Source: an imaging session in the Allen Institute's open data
# Twitches and 4 Hz lapses: inhibition in the visual cortex of a resting mouse

A mouse sitting still in front of a film looks as if it is in one steady state. The inhibitory neurons of this mouse's visual cortex were in nothing of the kind. About eleven times a minute the animal twitched, rocking its wheel by a few millimetres, and a pulse of activity passed through interneurons at every depth. Four or five times a minute, usually with the wheel motionless, the opposite happened. The inhibitory network rippled at about 4 Hz for two or three beats, and most of its cells lost activity. These lapses favoured certain passages of the film, but no passage produced one dependably.

Depth organised much of this. The deeper interneurons lost most in the lapses, while the upper ones gained most from running. And when the footage changed, layer 1 and a small, mostly deep set of cells traded places for 27 minutes.

## The circuit and the experiment

Inhibition in the primary visual cortex comes from several families of neurons. From other work, parvalbumin cells inhibit the cell bodies of excitatory neurons, and somatostatin cells inhibit their dendrites. VIP cells mainly inhibit other interneurons. Layer 1, just under the surface, has its own interneurons, many marked by the gene NDNF, which sit among long-range inputs and the tips of excitatory dendrites.

In this six-month-old male, the fast calcium indicator jGCaMP8s was targeted to all inhibitory families together. The recording follows 478 cells in a column 400 µm wide, at eight depths from 35 to 315 µm: layer 1, layers 2/3 and perhaps the top of layer 4. Family names attached to these cells below are guesses. Activity is given as ΔF/F, the percentage rise in fluorescence above a cell's baseline, and changes in it as percentage points. The baseline is not silence, so halving ΔF/F does not mean halving the firing rate.

This was a passive session, with no task. The mouse watched 26 minutes of clips shown once each, then one 81-second film looped 20 times, then 24 more minutes of clips shown once. It ran in short bouts for 16% of the time. "Rest" here means at least five seconds away from any running. The footage itself and the pupil could not be examined.

## Interneurons lose activity in brief 4 Hz bursts

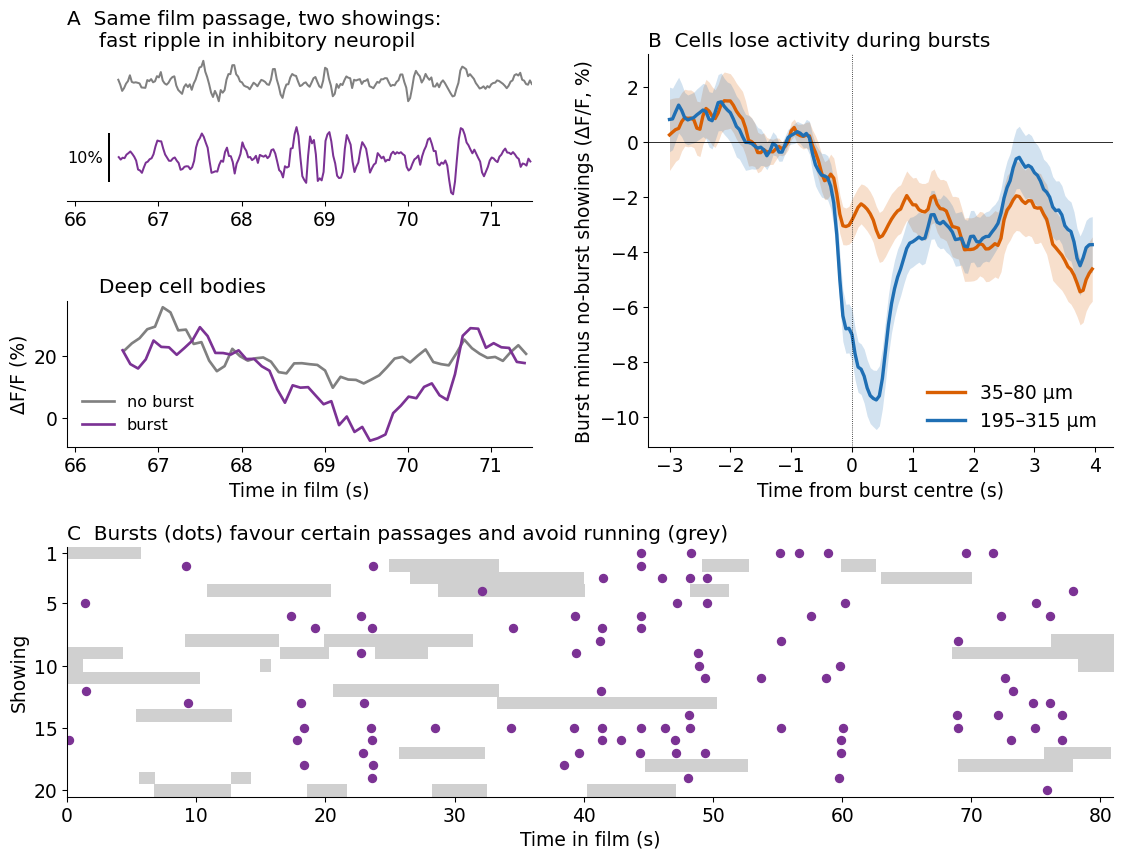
*A: an unusually long burst, and the same passage on another showing. B: the loss of activity around bursts, relative to the level just before, with standard errors. C: every burst in the looped film.*

The rhythm was clearest in the neuropil, the mesh of inhibitory axons and dendrites between the cell bodies. Each depth was sampled 10.7 times a second, but pairs of depths were visited in turn, so together they resolve faster events. During the loop the neuropil produced 92 bursts, defined as 3.5–7 Hz ripples of at least three times the usual size that the average film response did not explain. The count depends on that cut-off: 50 reached four times the usual size. Their median frequency was 4.2 Hz, with the middle half between 3.4 and 4.7 Hz. A typical burst held only two or three cycles and lasted about half a second, as brief as this measurement can resolve. Cell bodies took part, and 95% of them swung roughly in phase with the neuropil.

Although the cells were moving together, they were less active overall. Across 70 bursts with the wheel motionless, mean ΔF/F fell from 20% to 9%. At the same moments of the film on equally still showings without a burst, it fell only from 20% to 16%. The extra loss was significant in 62% of cells, while 5% gained activity.

Cells at 195–315 µm lost a median of 8.2 points, against 3.7 points for cells at 35–80 µm. The deep cells reached their low point 0.4 s after the centre of the burst and made up most of the loss within a second. The remaining deficit of about 3 points need not be an after-effect, since activity was similarly low four to eight seconds before bursts.

Movement of the brain is a poor explanation, because bursts came when the wheel moved least. The loss was also present in the cells' raw fluorescence, before any neuropil signal was subtracted. Nor was it peculiar to the loop. In the clips shown once, 159 sudden dips of the deep cells were led by three times the usual power in this frequency band, whereas sudden peaks were led by only 1.5 times.

These events are probably the inhibitory side of a rhythm known from electrical recordings. Bouts of 3–5 Hz oscillation in mouse visual cortex reduce neurons' responsiveness (Einstein and colleagues, 2017) and have been tied to the loop between thalamus and cortex (Nestvogel and McCormick, 2022), though their origin is debated. Voltage imaging shows brief bouts arising both spontaneously and after a visual stimulus (White and colleagues, 2026). If these are the same events, they are not periods of sustained extra firing by interneurons. More likely the network loses its excitation between beats, and the interneurons fall quiet with it. Layer 1 may be partly spared because it draws on more distant inputs, or its slower calcium signals may simply blunt a brief dip.

## Bursts favour certain passages and a still animal

Bursts came 4.5 times a minute at rest. Only one fell during running, where about 11 would be expected from the passages the mouse ran through (p < 0.001). Even within rest they avoided movement: the wheel was stirring for 3% of the time around a burst, against 9% at the same film moments in general.

They also returned to the same passages. The one-second windows around bursts on alternate showings covered 32% of the film, yet caught 71% of the bursts on the other showings. Still, no moment produced a burst on more than 10 of the 20 showings. A single showing held anywhere from one burst to 13.

What sets them off is unsettled. Stimuli made familiar over days are reported to promote a similar rhythm, but within this half hour bursts showed no trend (4.0 a minute in the first ten showings, 5.0 in the last ten; p = 0.89 for a trend). They tended to come as visual drive fell away, but that tendency was borderline (p = 0.08). One guess is that some images give the circuit a push, and that whether it rings depends on the animal's state, of which only movement was measured here. Either way, identical footage met quite different amounts of interneuron activity from one minute to the next.

## A twitch of a few millimetres recruits nine cells in ten

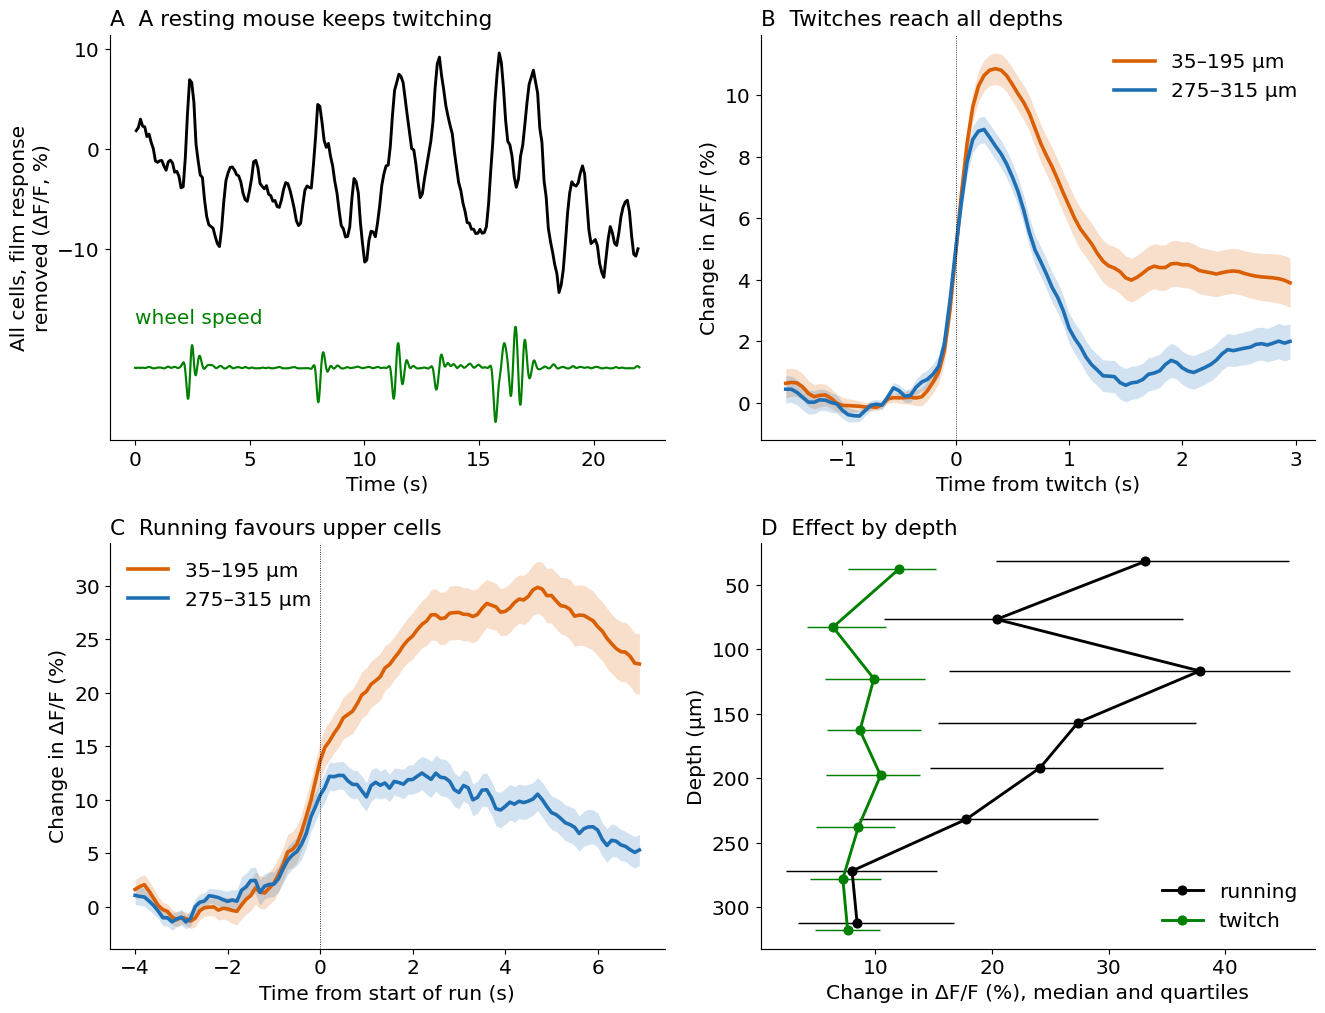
*A: twitches and population activity during rest. B and C: average responses to twitches and to the start of running, with standard errors; note the different scales. D: both effects at each depth.*

A typical twitch lasted half a second and moved the wheel 4 mm in total, back and forth. Across 347 isolated twitches, 91% of interneurons were significantly excited and 1.5% were suppressed. The median rise was 8.6 points, about twice the median response to a cut between clips. After the briefest twitches, activity peaked at 0.2 s and was half gone by 0.7 s.

The response depended only weakly on the size of the movement. The smallest quarter of twitches, about 1 mm of travel, raised cells by 5 points. The largest quarter, about 12 mm, raised them by 11. Twitches that followed a longer pause gave slightly larger responses (rank correlation 0.20), perhaps just because activity had sunk further in the meantime.

These small movements account for much of what would pass for noise. During rest, wheel motion predicted 41% of the moment-to-moment variance in population activity that the film left unexplained, judged on held-out showings. The response kept its size when the film's own contribution was removed. A shift of focus should brighten some cells and dim others, yet more than 99% brightened in raw fluorescence, and the signal outlasted the movement.

A twitch could move the eyes and so act as a visual event. However, the cells that responded most to twitches were those that responded most to running (rank correlation 0.64), and much less those that responded to cuts (0.27). That favours an internal signal of movement or arousal. Ramadan and colleagues (2022) likewise found that fidgets are broadcast evenly across layers of visual cortex. This session shows that the broadcast reaches nearly the whole inhibitory population sampled.

## During a run, the response builds up in the upper cells

Running excited 82% of the cells, in line with reports that several interneuron families are recruited by locomotion during visual stimulation (Pakan and colleagues, 2016). Its effect depended steeply on depth. Cells at 35–195 µm rose by a median of 30 points and cells at 275–315 µm by 8. For twitches the same two groups rose by 9 and 7 points. A deep interneuron thus responded about as much to a twitch as to a run.

Both groups rose together as a run began. The deep cells then levelled off, while the upper cells kept climbing for two or three seconds. Each cell's running response was a stable trait, correlating at 0.91 between the loop and the other footage. The depth difference held for matched moments of the film and, more weakly, in raw fluorescence. It narrowed to 13 against 8 points among the dimmest cells, so optics may exaggerate it.

Few cells were suppressed by running. Nineteen fell significantly, 14 of them at 235 µm or deeper. Only four of the 19 dimmed in raw fluorescence, so some may simply have failed to rise with their surroundings.

The gradient needs no signal peculiar to running. A twitch raised both groups to a similar peak, but it faded more slowly in the upper cells. Adding up the responses to movements at rest, as if a run were one unbroken twitch, predicted rises of roughly 26 points in the upper cells and 11 in the deep ones. It also predicted which individual cells would gain most (correlation 0.88).

The simplest reading is that movement reaches all depths, and that its effect accumulates where it lasts longest. The persistence could come from acetylcholine acting on VIP and layer 1 cells, or partly from slower clearance of calcium in them. In molecularly identified interneurons, the VIP family and the Lamp5 family, which is common in layer 1, are most active in running, whereas parvalbumin cells favour oscillating rest (Bugeon and colleagues, 2022). A changing mix of families with depth could produce this gradient.

## Layer 1 is quieter during the loop, from the first showing

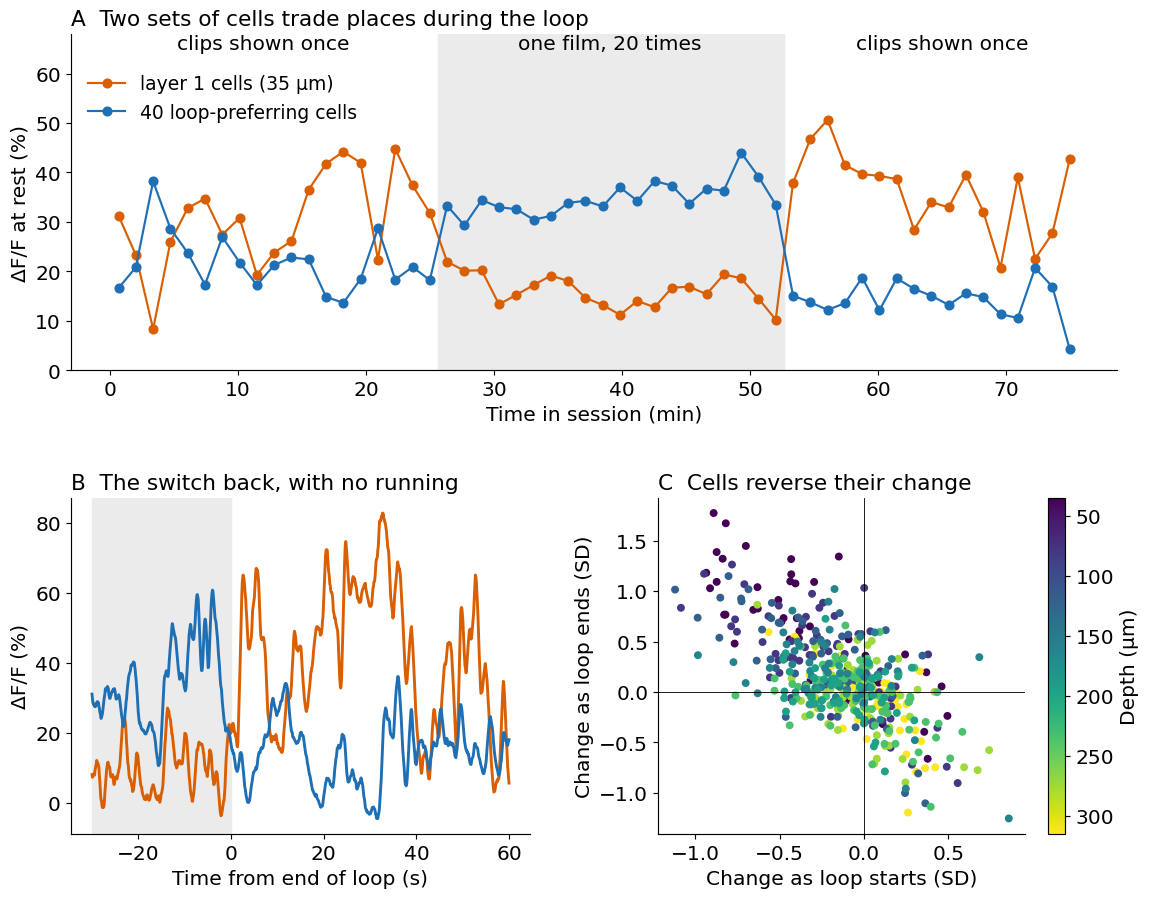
*A: activity at rest through the session. B: the end of the loop, in the same colours. C: each cell's change at the two boundaries, in standard deviations of its own activity.*

At rest, the 52 cells of the top plane averaged 34% ΔF/F during the first set of clips, 16% during the loop and 36% afterwards. When the loop ended they rebounded within seconds, with no running. The effect faded with depth, and from 235 µm down the typical cell hardly changed.

Individual cells undid at the second boundary what they had done at the first (correlation −0.67), which steady drift would not produce. At both boundaries, the shift of upper relative to deep cells exceeded that at any of 66 comparison times within blocks. Twitching was about equally common in all three blocks.

This looks like habituation followed by a response to novelty, and there is precedent: VIP cells are driven by novel images and much less by familiar ones (Garrett and colleagues, 2020). The timing argues against habituation within the session as the main cause. Layer 1 was already down to 22% on the first showing, two thirds of the way to its later level, before anything had repeated. It then showed no significant trend over the 20 showings (p = 0.27). Of 49 single clips with enough rest to judge, six held it as low as that first showing, though only one as low as the loop's average.

The likelier cause is the content of this particular film, although whether the mouse had seen it on earlier days is unknown. Layer 1 clearly depends on the scene in view: within the film, its average swung between about 0% and 39% from one passage to another. Its low level through the loop may simply reflect the same weakly driving passages coming round again.

## Forty cells do the reverse

When the loop ended, 108 cells rose and 40 fell by more than 0.4 standard deviations of their own activity, the two ends of a continuum. The other boundary gives an independent check. Of the 108, all but seven had fallen when the loop began, and all 40 of the others had risen. These loop-preferring cells, 8% of the population, averaged 20% ΔF/F before the loop, about 35% during it and about 15% afterwards. They too had switched by the first showing, when they averaged 33%.

The two sets differed in other ways. Of the 108 cells that preferred the clips, 94 lay at 160 µm or shallower. Of the 40 loop-preferring cells, 26 lay at 235 µm or deeper. The loop-preferring cells followed the film more faithfully, with a median correlation between single showings of 0.52 against 0.32. They gained far less from running, 9 points against 34, though other deep cells also gained only 12.

At rest, the sets also moved weakly in opposition from second to second during the clips shown once (correlation −0.23). This is poorer evidence than the block switch, because in raw fluorescence, where all cells share a neuropil signal, the correlation was +0.32. The fall at the end of the loop, by contrast, appeared in the raw fluorescence of all 40 cells.

My guess is that many of the 40 are somatostatin cells. Such cells send axons up to layer 1, and in auditory cortex they tightly control the sensory responses of NDNF cells (Abs and colleagues, 2018). In visual cortex, somatostatin and VIP cells prefer strong and weak contrast respectively (Millman and colleagues, 2020). Footage that favoured somatostatin cells would push the upper interneurons down in just this way. Opposite visual preferences with no direct connection would fit too.

## The film drives every cell, in a few large groups

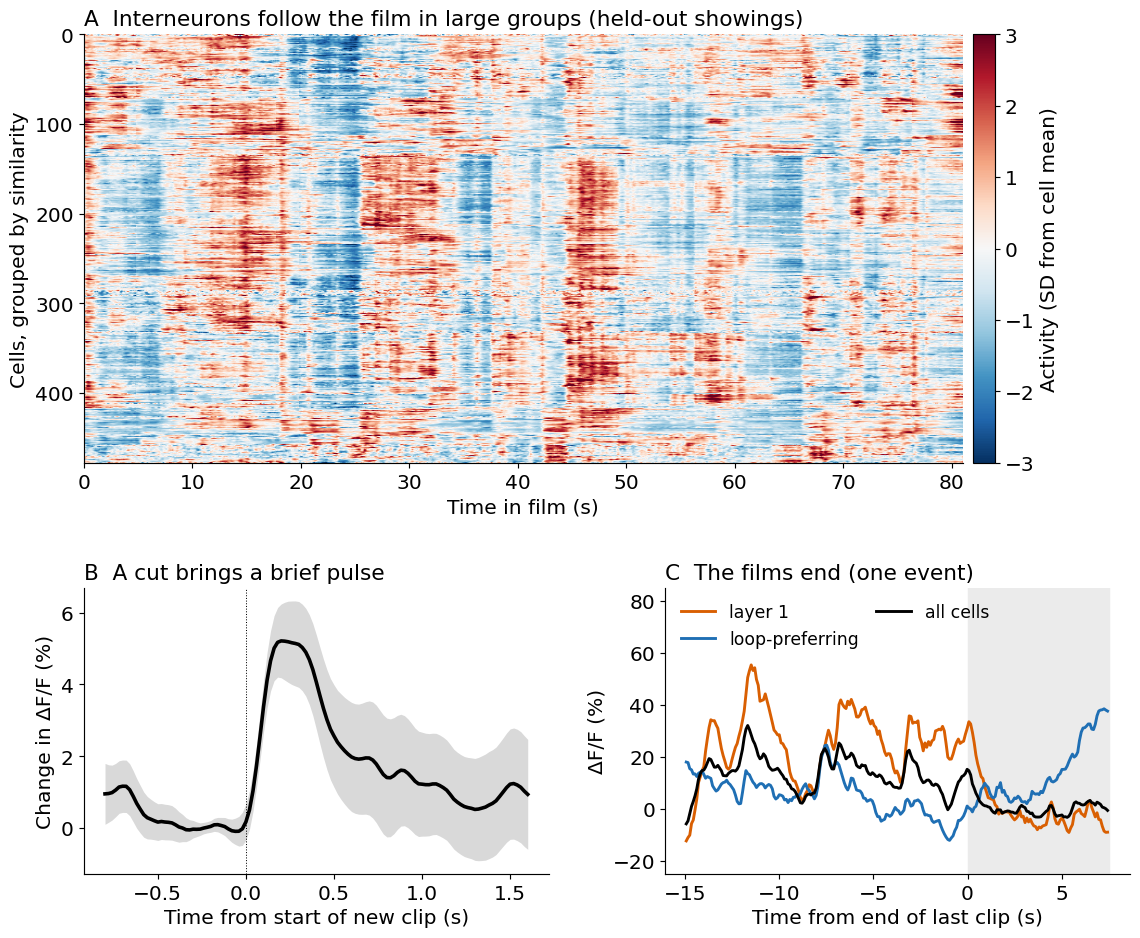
*A: average responses to the looped film, with cells ordered using the other half of the showings. B: the mean response to 53 cuts between clips. C: the end of the last clip; grey marks the time after it.*

Underneath these changes of state lay a strong visual response. All 478 cells followed the looped film better than chance. The median correlation between single showings was 0.35, and it varied little with depth. Cells rose and fell in large groups, and five shared time courses carried 68% of the repeatable response. They were far from unanimous, since the film responses of a typical pair correlated at only 0.20. Population activity on a held-out showing identified the correct second out of 81 in 82% of cases. This fits the usual view that interneurons pool input from many excitatory neighbours, while keeping enough differences to tell scenes apart.

A cut to a new clip excited 36% of cells significantly and suppressed 1%. The population pulse peaked at about 0.2 s and was half gone by 0.5 s, allowing for an inferred two-second offset in the logged film times.

When the last clip ended and the screen presumably went blank, the population gave no such pulse. Instead 83% of cells dropped below their recent level. Mean ΔF/F settled near zero, against 13% over the preceding 15 seconds and 19% at rest during the films. The loop-preferring cells were an exception and climbed over the final seconds, which simple tuning to strong contrast would not predict. This happened once, in the last seven seconds of recording, but the five seconds before the first clip looked similar. The population then averaged 5%, layer 1 −13% and the loop-preferring cells 17%. These two glimpses suggest that much of the standing activity in this circuit, especially in layer 1, is kept up by what the animal sees.

## What one session can say

In this mouse, interneuron activity varied on three time scales. Twitches and bursts moved it up and down within a second. During runs, the response to movement built up in the upper cells over several seconds. A change of footage shifted the balance between layer 1 and a deeper minority for as long as that footage played. The cell families, the transmitters and the source of the rhythm remain inferences, and the effect on excitatory neurons was not recorded. The sharpest predictions are that the 40 loop-preferring cells will prove rich in somatostatin cells, and that an electrode would find a 3–5 Hz bout under the lapses.

